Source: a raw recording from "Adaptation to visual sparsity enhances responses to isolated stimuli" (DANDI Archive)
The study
The authors image genetically targeted neurons of the motion-vision pathways in the optic lobe of living, head-fixed fruit flies by two-photon microscopy while the fly views light and dark patterns. They ask whether responses depend on stimulus sparsity, that is, whether contrast changes are rare and isolated or dense. The optic lobe is built of repeating columns; neighbouring columns serve neighbouring points of the visual field.

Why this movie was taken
It is one of many recordings in the collection, not chosen for what it shows, and may be uneventful. Mi1 neurons (ON-pathway medulla cells; female, 2-7 days old, +;UASGC6f;R19F01) express GCaMP6f, brighter with more calcium. One plane. Top: fluorescence. Bottom: change from each pixel's clip median (grey none, white brighter, black dimmer). First minute of 10; 168 frames, each averaging 3 raw frames, about 0.35 s apart (rate inferred, times approximate). Stimuli and their timing are not recorded; scale unknown; orientation may be rotated or mirrored. Background was subtracted and images smoothed; bleaching was not corrected. Speckle is photon noise; paired black and white edges may be tissue motion; faint stripes may be stray stimulus light.

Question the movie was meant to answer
Does calcium in Mi1 neurons change during visual stimulation, and if so where, when and in which direction?

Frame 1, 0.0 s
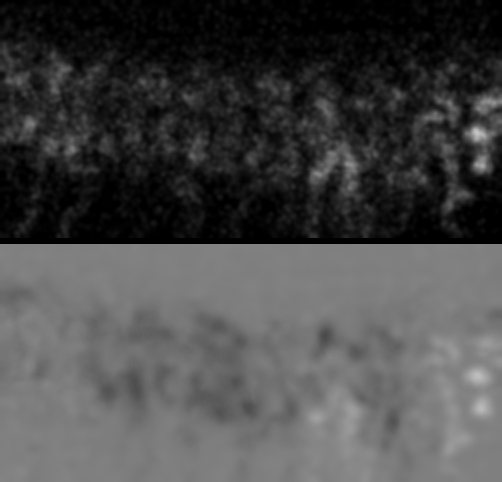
Mi1 is a columnar neuron of the fly's medulla, with one cell per column, so a row of Mi1 arbors samples a row of neighbouring points in visual space. From other work, photoreceptors drive the lamina neuron L1, whose glutamate inhibits Mi1. Brightening silences L1 and releases that inhibition, so Mi1 depolarises and calcium enters. Other glutamate-gated and GABA-gated chloride inputs help shape this ON response, so L1's direct synapse is not the whole story (PMC6845231). Mi1 then excites the direction-selective T4 cells, most likely with acetylcholine (PMC5435463). Mi1 branches mainly in layers M1, M5 and M9/10, joined by a thin neurite. The experiment asks whether the calcium signal depends on how rare or dense the contrast changes are.

Here the arbors of many columns form a continuous band of patchy neuropil, with thin neurites leaving one side. The dark space beyond the other edge lacks labelled processes. Which medulla layers these are cannot be told from this plane.

Calcium is already uneven along the row. Two compact varicosities in the column at one end (the far end from here on), and a forked pair of processes partway along, sit above their clip median, while a broad group of columns between the middle and the other, near end sits about half below theirs. Neighbouring columns are therefore probably in different states, as expected if each reports local light, though with stimulus timing unknown, spontaneous activity could also contribute.

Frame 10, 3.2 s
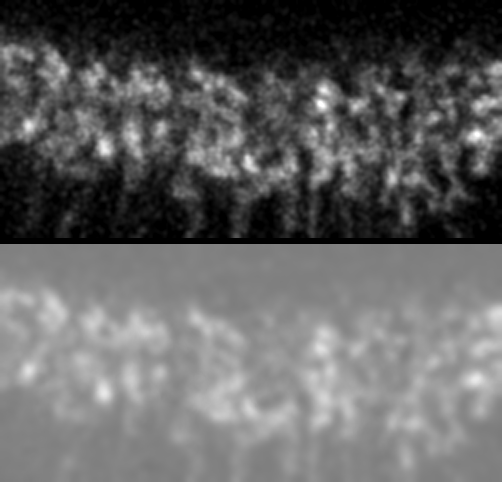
Calcium rises in Mi1 cells along almost the whole row, after several briefer, more local changes. The two varicosities in the far-end column lose their early calcium signal within about a second. Next, one column past the middle brightens through the depth of its arbor at 1.1 s, followed by its neighbours toward the far end at 1.4 s. The near-end column then brightens strongly by 1.8 s while its neighbours do not, and most of these local gains have faded by 2.1 s. The formerly low columns toward the near end climb by 2.8 s, and by 3.2 s nearly every arbor and several neurites are well above their median, by roughly 70 to 110% along the row.

Arbors brighten in place while the unlabelled space stays dark, which favours a true calcium rise over tissue motion or stray light. The local episodes fit columns sampling separate points of light. The broad rise, complete within one 0.35 s step, probably reflects brightening across many of those points, releasing Mi1 from L1 inhibition, though a shared change in the fly's state could also contribute.

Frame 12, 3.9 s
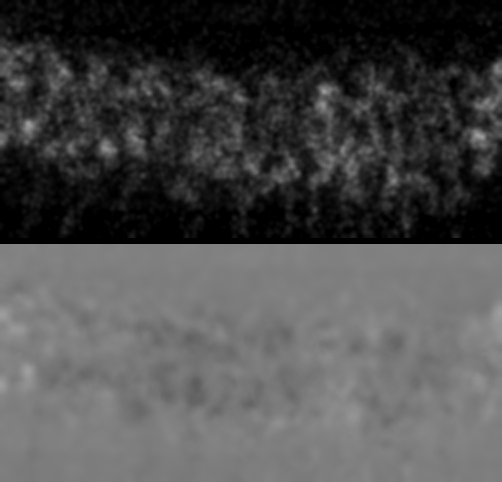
Mi1 cells along the row clear their calcium within about 0.7 s, so the shared rise was a brief transient rather than a lasting change of level. The decline is not uniform. By 3.6 s the columns in the middle of the row have lost more than half of their gain, whereas the far-end column, the column just past the middle and those at the near end keep most of theirs. By 3.9 s these too have dropped. Most arbors now sit near their median, several in the middle slightly below it, and only faint excess remains at the two ends.

The arbors dim in place, which argues against a large focus shift, and bleaching would not follow such a rise and fall. Probably the excitation ended, either because local light dimmed and L1 resumed inhibiting Mi1, or because the response to brightening is itself transient. Pumps and exchangers would then remove calcium. The staggered decline fits columns receiving different local input, but indicator decay blurs when each input ended.

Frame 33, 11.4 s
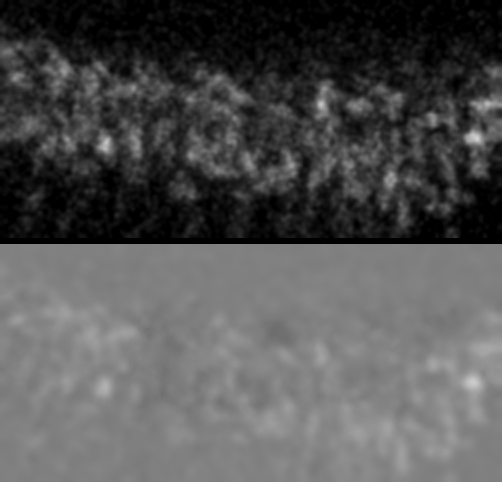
Mi1 cells along the whole row now cycle together, losing and regaining calcium about every 2 s. Calcium bottoms at 4.6, 6.7, 8.5 and 10.7 s, each time roughly 60% below median, and peaks modestly above it at 5.3, 7.1, 9.2 and 11.4 s. The four dips are about equally deep, and in each of them every part of the row reaches its minimum together within the 0.35 s sampling. The peaks are patchier: a varicosity toward the near end and one in the far-end column stand out at 9.2 and 11.4 s, while several arbors between the near end and the middle barely pass their median.

Mi1 therefore probably keeps some calcium between peaks that can be driven down as well as up, as when L1 is activated artificially (PMC6079023). A full-field alternation of light and dark would explain the rhythm, since each darkening depolarises L1, whose glutamate opens chloride channels on Mi1. The dips do not deepen or drift, which rules out bleaching, and the same arbors dim without moving, so a focus shift is unlikely. Without stimulus timing, the link to darkening remains a guess.

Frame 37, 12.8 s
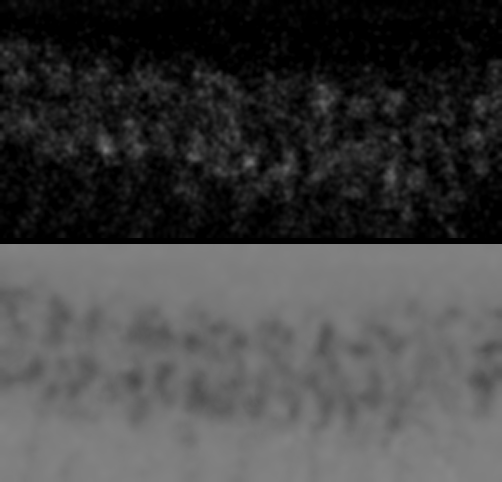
Mi1 cells across the whole row lose calcium again, in the fifth shared dip since the rise at 3.2 s, and stay low for two successive frames. Most arbors are still at or slightly above their median at 11.7 s and about a quarter below it by 12.1 s. The steepest fall comes by 12.4 s, with little further change at 12.8 s. The far-end varicosity that stood out earlier sinks below its median, while a few compact varicosities elsewhere stay close to theirs, so loss is not equal everywhere.

This dip comes about 2 s after the last, on the same beat as the earlier ones, and bottoms at the same depth. Such regular synchrony suggests shared, repeated input, probably widespread darkening that restores L1's inhibition. Voltage-gated calcium entry would then shrink while pumps keep extruding calcium. The same arbors remain recognisable as they dim, which favours a calcium drop over a focus shift.

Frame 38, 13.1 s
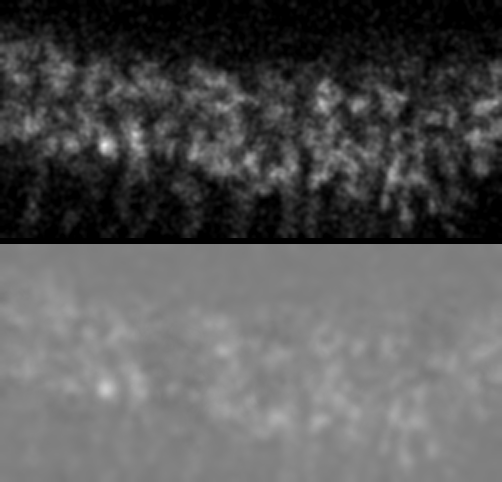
Mi1 cells across the row refill with calcium within one frame interval, about 0.35 s, on schedule for the 2 s cycle: the last peaks came at 9.2 and 11.4 s. Nearly every arbor goes from below its median to at or modestly above it, and the neurites leaving the band become visible again. The largest gain is in a compact varicosity toward the near end that had stayed near its median during the dip, with its neighbouring column also rising; a narrow group of columns just beyond them, toward the middle, only returns to about median.

Most likely, widespread brightening silenced L1 and ended its glutamate inhibition, letting Mi1 depolarise and voltage-gated channels admit calcium. The rise is faster than the fall that preceded it, as expected if calcium enters quickly through channels and leaves more slowly through pumps and indicator unbinding. Columns probably differ in local light, indicator level or how much of each arbor lies in this plane. The same arbors brighten in place, favouring a real calcium rise.

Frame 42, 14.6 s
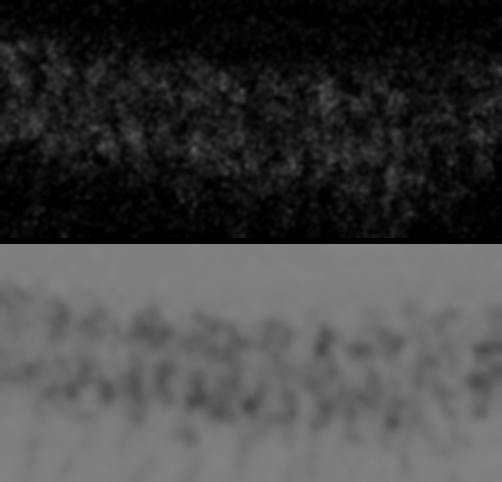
Mi1 cells pass their peak, settle at a patchy middle level, and then lose calcium together in the sixth row-wide drop of the 2 s rhythm. At 13.5 s the varicosity that had gained most has already faded, and most arbors are close to their median. By 13.8 s the columns differ: groups at the near end and past the middle still hold a modest excess, while those between have slipped below their median. These differences vanish by 14.2 s as nearly every arbor falls below its median, and by 14.6 s the drop deepens throughout the arbors and the neurites fade.

The first phase fits the known Mi1 response to a steady light step, a calcium transient that decays to a plateau (PMC6845231), with local differences between columns on top. The second probably reflects widespread darkening, with glutamate from L1 inhibiting Mi1 while pumps clear calcium. Larger drops in varicosities may partly reflect their brighter baseline, because the change is not normalised. The arbors stay recognisable in place and none brighten, which favours falling calcium over a focus shift.

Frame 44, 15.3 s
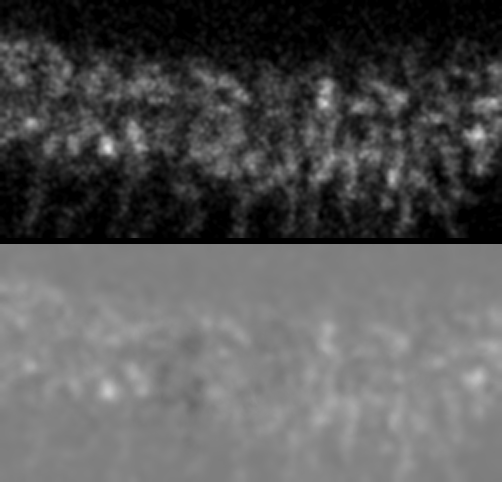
Mi1 cells along the row refill with calcium over about 0.7 s, ending the sixth shared drop and keeping the rhythm, since this peak comes 2.1 s after the last. By 14.9 s most arbors have regained about half of their loss but remain below their median, with a narrow group between the near end and the middle lowest. By 15.3 s most exceed their median and the neurites reappear, while parts of that group still lag.

The strongest gains are in a compact varicosity and its neighbouring column beside the lagging group, and in a varicosity at the far end. The first pair and the laggards resemble the pattern at 13.1 s, so lasting differences between columns, such as indicator level or plane depth, may contribute alongside local light.

Widespread brightening probably relieved L1's inhibition again, letting calcium enter faster than pumps removed it. The rise looks slower than the one-step rise at 13.1 s, which may only mean that the 0.35 s sampling caught this one partway. Arbors brighten in place, so refocusing is unlikely.

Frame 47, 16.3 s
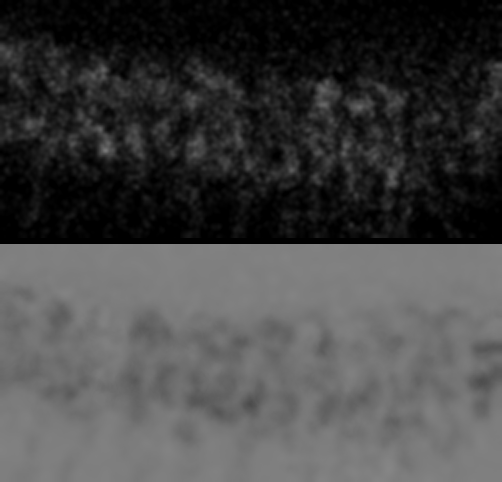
Mi1 cells again lose calcium in two phases: a patchy decline, then the seventh row-wide drop of the rhythm. At 15.6 s most arbors are back near their median and the far-end varicosity has lost its gain, while the compact varicosity toward the near end keeps part of its own. By 16.0 s two groups of columns, one around that varicosity and one past the middle, stay modestly above their median, while the columns between them and those at the far end slip below. By 16.3 s nearly every arbor is low, by about 40 to 50%.

The peaks since 3.2 s, seven of them, recur every 2.0 s on average, the mark of a repeated stimulus. Two other flies filmed over the same first minute show seven similar cycles at almost the same times, so the rhythm comes from the stimulus programme and not from this fly's movements or state. Alternating full-field light and dark is the likeliest cause, with darkness restoring L1's glutamate inhibition. The patchy phase probably reflects decay from the ON transient toward a plateau, with local light or lasting column differences added.

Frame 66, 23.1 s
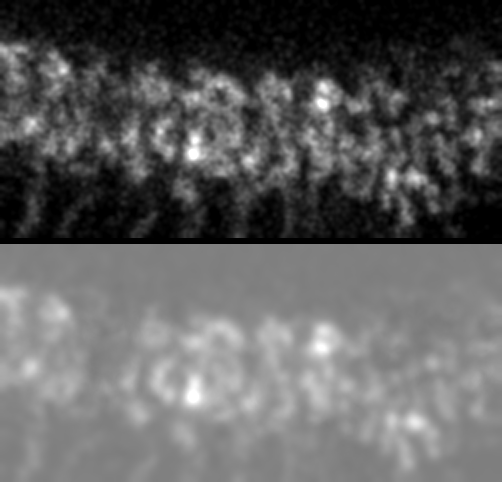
Mi1 cells stay low in calcium for several seconds, then recover column by column before rising together to one of the strongest levels so far. The drop begun at 16.3 s reaches its lowest at 17.0 s, 70 to 80% below median and deeper than any trough of the 2 s rhythm, and is still broad at 18.5 s. By 19.9 s a narrow group past the middle begins to recover, and by 20.9 s columns just before the middle follow. At 22.0 s several arbors between the near end and the middle, and one near the far end, exceed their median while the near end and a group past the middle remain low. By 23.1 s nearly all are high, with peaks in compact varicosities and neurites clearly visible.

The rhythm has stopped: no rise comes near 17.4, 19.4 or 21.4 s, which suggests a new stimulus epoch. Probably, sustained darkness kept L1 inhibiting Mi1, then small bright patches released single columns before brightening reached nearly all. The deeper floor suggests that the dips of the rhythm ended before calcium had fully cleared. The staggered recovery would not follow from a focus shift alone.

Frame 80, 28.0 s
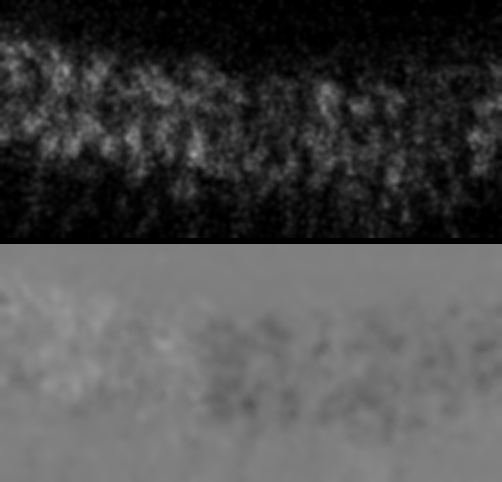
Mi1 cells hold high calcium along the row for about four seconds, far longer than the earlier transients, and a second peak crosses the row before they clear it. By 23.8 s the rise is strong in every column and in the neurites, including a narrow group still lagging at 23.1 s. Calcium then sags by 25.2 s without returning to median. A second peak follows: at the far end at 25.6 to 25.9 s, in the middle by about 26.1 s and at the near end by 26.6 s, each part of the row fading as the next one peaks. The far half is the first to clear, by 27.7 s, and by 28.0 s only the near end is still barely above median.

The first, shared rise followed by a lower level fits an ON transient and plateau in every column. The ordered second peak, crossing the row in about 0.7 s, probably reflects a bright pattern moving across visual space and releasing L1's inhibition in one column after another, before darkening restored it. Opposite changes in recognisable arbors argue against bleaching, defocus or a single shared state change.

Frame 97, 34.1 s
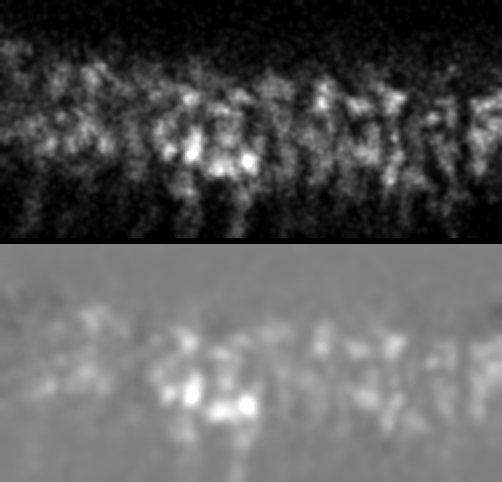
Mi1 cells first lose calcium together, then refill as a mosaic in which separate groups of columns rise at different times. Nearly every arbor is below its median from 28.4 to 29.1 s. By 30.2 s a narrow group just past the middle gains calcium along its depth; by 31.2 s it has weakened, while columns between the near end and the middle rise. The near end brightens for a moment at 31.6 s. At 32.0 s most of the row is high, most strongly in columns between the middle and the far end, where neurites also fill. That side fades by 33.0 s and climbs again by 34.1 s, when compact varicosities in two neighbouring columns before the middle peak along with their neurites.

A group nearer the near end stays below its own median from 31.2 to 32.0 s and partly at 33.0 s, which low indicator level alone would not explain. Probably local brightening releases L1's inhibition in some columns while others remain inhibited. Recognisable arbors brighten at different times, so a focus shift or one shared state change is unlikely to explain the pattern, though either could alter its size.

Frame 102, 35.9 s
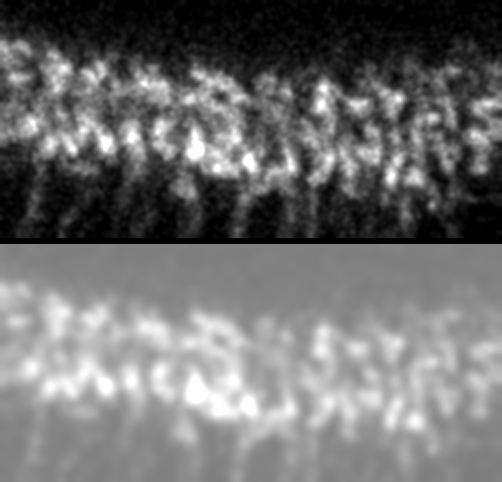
Mi1 cells split into two blocks with opposite calcium changes before the whole row fills. From 34.1 to 35.1 s, the columns holding the two peak varicosities stay high and fill through the depth of their arbors, joined by columns between them and the nearer end. Columns on the other side of the middle instead fall to or slightly below their median. The border is only about one column wide. The low block then refills by 35.5 s, and by 35.9 s every column is high, including the nearer end column, which had lagged, and more neurites are visible.

Such a sharp border between recognisable arbors argues against a focus shift or one shared state change. Probably a light-dark edge fell across this part of visual space, so L1 inhibited one block while the other was released, and brightening then reached both. Sustained calcium in the first block could reflect prolonged or repeated input, with slow indicator decay helping to bridge gaps. State-dependent gain might still enlarge the final rise.

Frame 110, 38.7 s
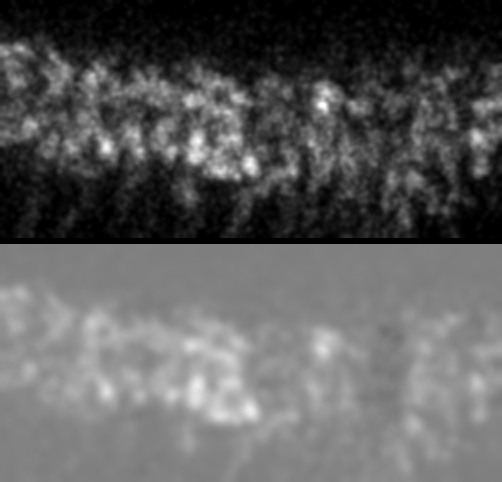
Mi1 cells hold a large calcium load along the whole row, pass a second peak from the near end to the far end, and then begin to clear. All columns are high at 36.2 s, when the paired varicosities in the far-end column brighten, and they sag together, fairly evenly, by 36.9 s. At 37.3 s the near-end columns refill strongly while those beyond the middle fall further. The peak reaches the columns around the middle by 37.6 s, and the far half, with the paired varicosities, by 38.0 s, as the near end fades. At 38.7 s the columns just before the middle retain most calcium, and a narrow group on the other side slips slightly below median.

The peak crosses the row in about 0.7 s, in the opposite direction to the one near 26 s. That order and reversal favour a bright pattern moving across the visual field, which would release L1's inhibition column by column, over patches lit independently. The shared sag before it fits decay of an ON transient. Opposite changes in the two halves again argue against a focus shift or shared state as the cause.

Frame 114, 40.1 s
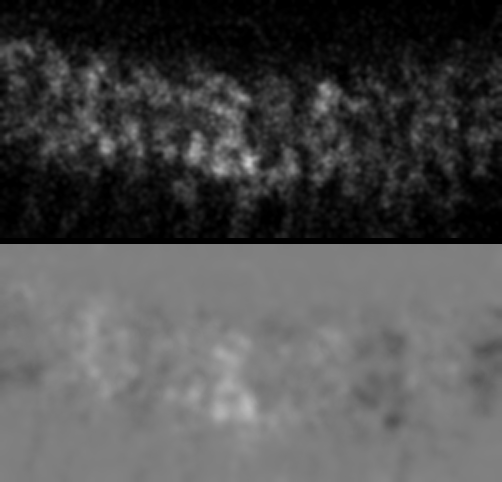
Mi1 cells top up calcium across most of the row, then lose it within about 0.7 s, and the columns neither fill nor empty in step. By 39.1 s the columns just before the middle and one column past it gain strongly. At 39.4 s the narrow group that had slipped below its median briefly refills, while the columns before the middle are already fading. The end column with paired varicosities does the opposite: it loses its excess by 39.1 s, while its neighbours are still gaining, and falls below median by 39.8 s. At 40.1 s most arbors are near their median and neurites have faded. The columns just before the middle keep a modest excess, whereas the narrow group and both ends are below.

Local darkening probably restored L1's inhibition at that end column first, then across most of the row, letting pumps outpace calcium entry. The lasting excess before the middle may reflect later input or simply decay from a higher peak. Arbors dim largely in place, though slight defocus could deepen the final shared fall.

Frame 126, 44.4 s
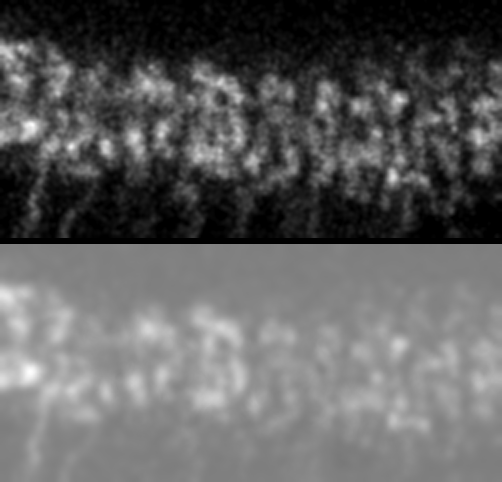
Mi1 cells empty of calcium along the whole row, then refill locally before every column rises. By 40.8 s even the columns just before the middle have lost their excess, and the loss deepens by 41.5 s. At 42.2 s these columns regain calcium first in varicosities at the neurite side of the band, then through their depth by 43.0 s. Columns near the end on that side rise too, along with a neurite, while the far side stays below median. By 43.7 s those near-end columns have partly faded as neighbouring varicosities gain. At 44.4 s nearly every arbor is high, most strongly in the near-end column, and several neurites are visible.

Darkening probably restored L1's inhibition everywhere, then local brightening released columns at different times before most received it. The early varicosities could reflect uneven calcium entry within one cell or separate cells crossing this plane. Recognisable arbors changing in opposite directions argue against defocus alone, although refocusing or higher state-dependent gain could enlarge the final rise.

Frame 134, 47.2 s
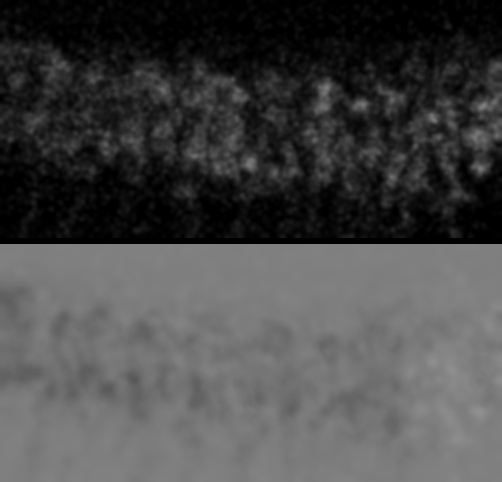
Mi1 cells pass a calcium peak along the row, from the near end that led at 44.4 s to the far end, before nearly all of them clear it. At 44.7 s near-half columns rise further, with two neighbouring compact varicosities strongest, while a narrow group just past the middle sags toward its median. The peak reaches the middle at 45.1 s. By 45.4 s columns past the middle and toward the far end are strongly high as the near end fades, and by 45.8 s the far-end column peaks. Neurites beneath the middle and far columns appear more clearly as those arbors fill.

The peak visits the columns in order and crosses the row in about 1.3 s, in the same direction as the one near 37.5 s but more slowly. A bright pattern moving across the visual field, releasing L1's inhibition column by column, explains this better than independent patches, which would rarely light up in strict sequence.

Calcium is more even at 46.2 s, then falls steeply by 46.9 s. At 47.2 s most arbors are below median, while the last columns to peak remain near theirs. Probably widespread darkening restored inhibition, with later input or slower clearance sparing the far end; defocus could not produce the sequence.

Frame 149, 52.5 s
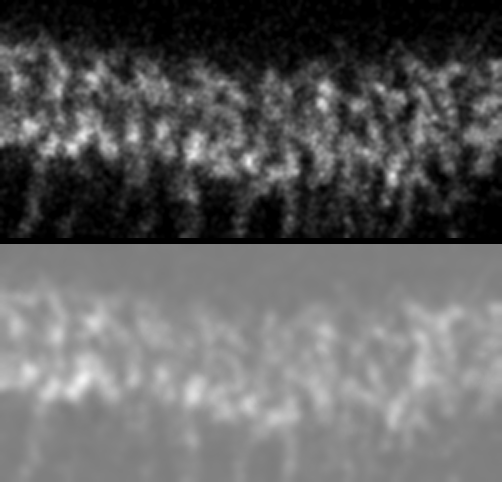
Mi1 cells first lose calcium along the whole row, then refill as separate blocks that merge into one of the strongest shared rises. By 48.3 s even the far-end columns, spared at 47.2 s, are below median. At 49.0 s a narrow group near the far end recovers while its neighbours toward the middle stay low, and by 49.7 s a near-end block is high beside a low block, with a border about one column wide. One low column near the far end then brightens strongly at 50.8 s, has fallen below median by 51.8 s, and refills by 52.5 s. By then nearly every arbor is high, most strongly in near-end varicosities on the neurite side, with neurites filled.

Probably darkening restored L1's inhibition, then patches of brightening lifted it column by column. The column that rose, fell and rose again suggests changing local input, which a fixed indicator difference or uniform refocusing would not explain. Higher state-dependent gain could still enlarge the final rise.

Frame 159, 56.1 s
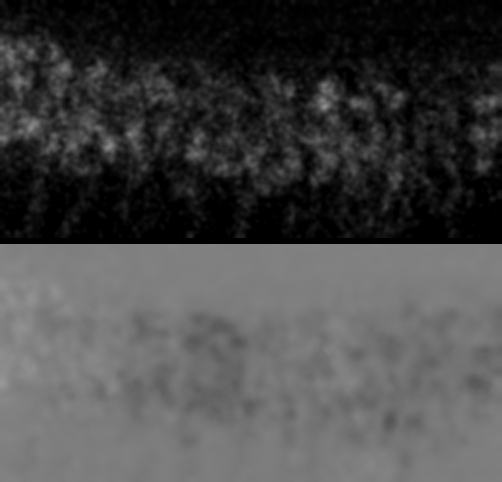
Mi1 cells hold a strong row-wide calcium load for about two seconds, pass a second peak from the far end to the near end, and then empty. At 53.3 and 53.6 s every column is high. The far end peaks first, at 54.0 s, and by 54.3 s the columns from just past the middle outward are strongest, with paired varicosities and neurites filled, as the near half fades. The peak stands around the middle at 54.7 s and between the middle and the near end at 55.0 s, when the far half has lost most of its excess. At 55.4 s the near-end column peaks last, at about three times its median, and by 56.1 s only the near end stays slightly above median, with a group between it and the middle lowest.

The peak crosses the row in about 1.3 s, close to the time taken by the near-to-far peak at 44.4 to 45.8 s but in the reverse direction. Probably a bright pattern moved the opposite way across the visual field, lifting L1's inhibition in each column in turn, before darkening restored it. Independent patches would hardly produce such ordered, mirrored sequences. A modest excess that lingers just past the middle shows that columns still clear at different rates or receive local input.

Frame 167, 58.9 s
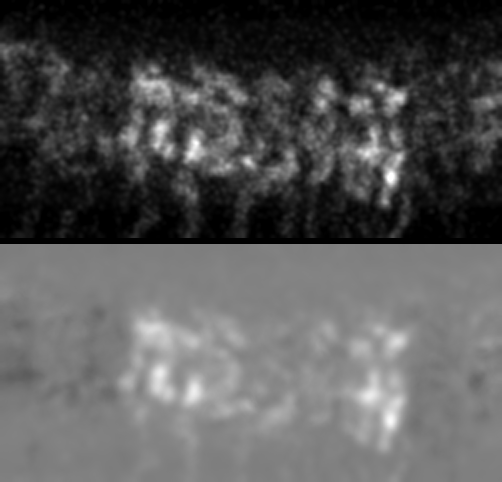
Mi1 cells refill with calcium column by column, while near-end cells, the last to empty, lose their remaining excess by 56.4 s and stay below median. One column between the near end and the middle begins rising at 56.4 s. By 57.2 s it is high through its depth, as is a column just past the middle, but the group between them is still low. That group fills by 57.9 s as the far-end column fades from its 57.5 s peak. By 58.9 s calcium is strongest in the near-half group and in columns before the far end, whose neurite-side varicosities rose first; the middle has weakened and several neurites are filled.

Probably separate patches of brightening lifted L1's inhibition in turn, while near-end columns stayed inhibited or received no new brightening. The skipped group fits independent patches better than one smoothly moving edge. Sharp borders and opposite changes argue against defocus, bleaching or a shared state change as the main cause, although state could scale the responses.

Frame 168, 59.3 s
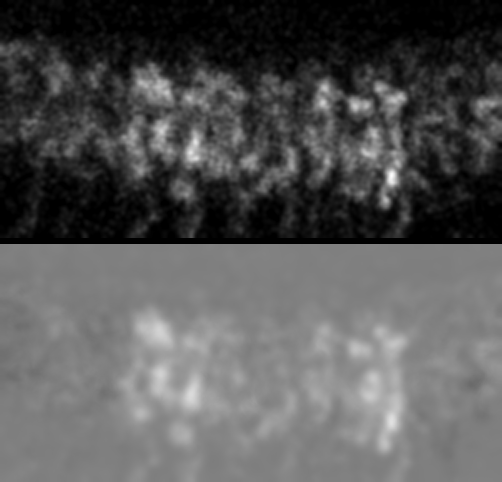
Mi1 cells keep the two-block calcium pattern, but the contrast along the row softens as near-end cells refill from about 20% below their median to about their median or just under it. The near-half group and the columns before the far end remain highest. Their brightest varicosities lose some calcium, as do arbors between the near-half group and the middle, while a column just past the middle gains slightly.

Brightening may have begun to release the near-end columns from L1's inhibition, as the earlier-driven columns pass their peak and pumps catch up with entry, but one frame cannot show whether this continues. A swelling on a neurite beneath the near-half group also brightens, but its outline and those of nearby varicosities change a little, so slight tissue movement may contribute.

Over the minute, Mi1 calcium moves from seven shared 2 s cycles to strong shared rises crossed by moving peaks, separated by mosaics of single columns and blocks. Other flies filmed over the same first minute repeat the cycles and the main shared rises within about a second, so these follow the stimulus programme. Which light change drove each one, and whether sparsity matters, cannot be read from the movie.

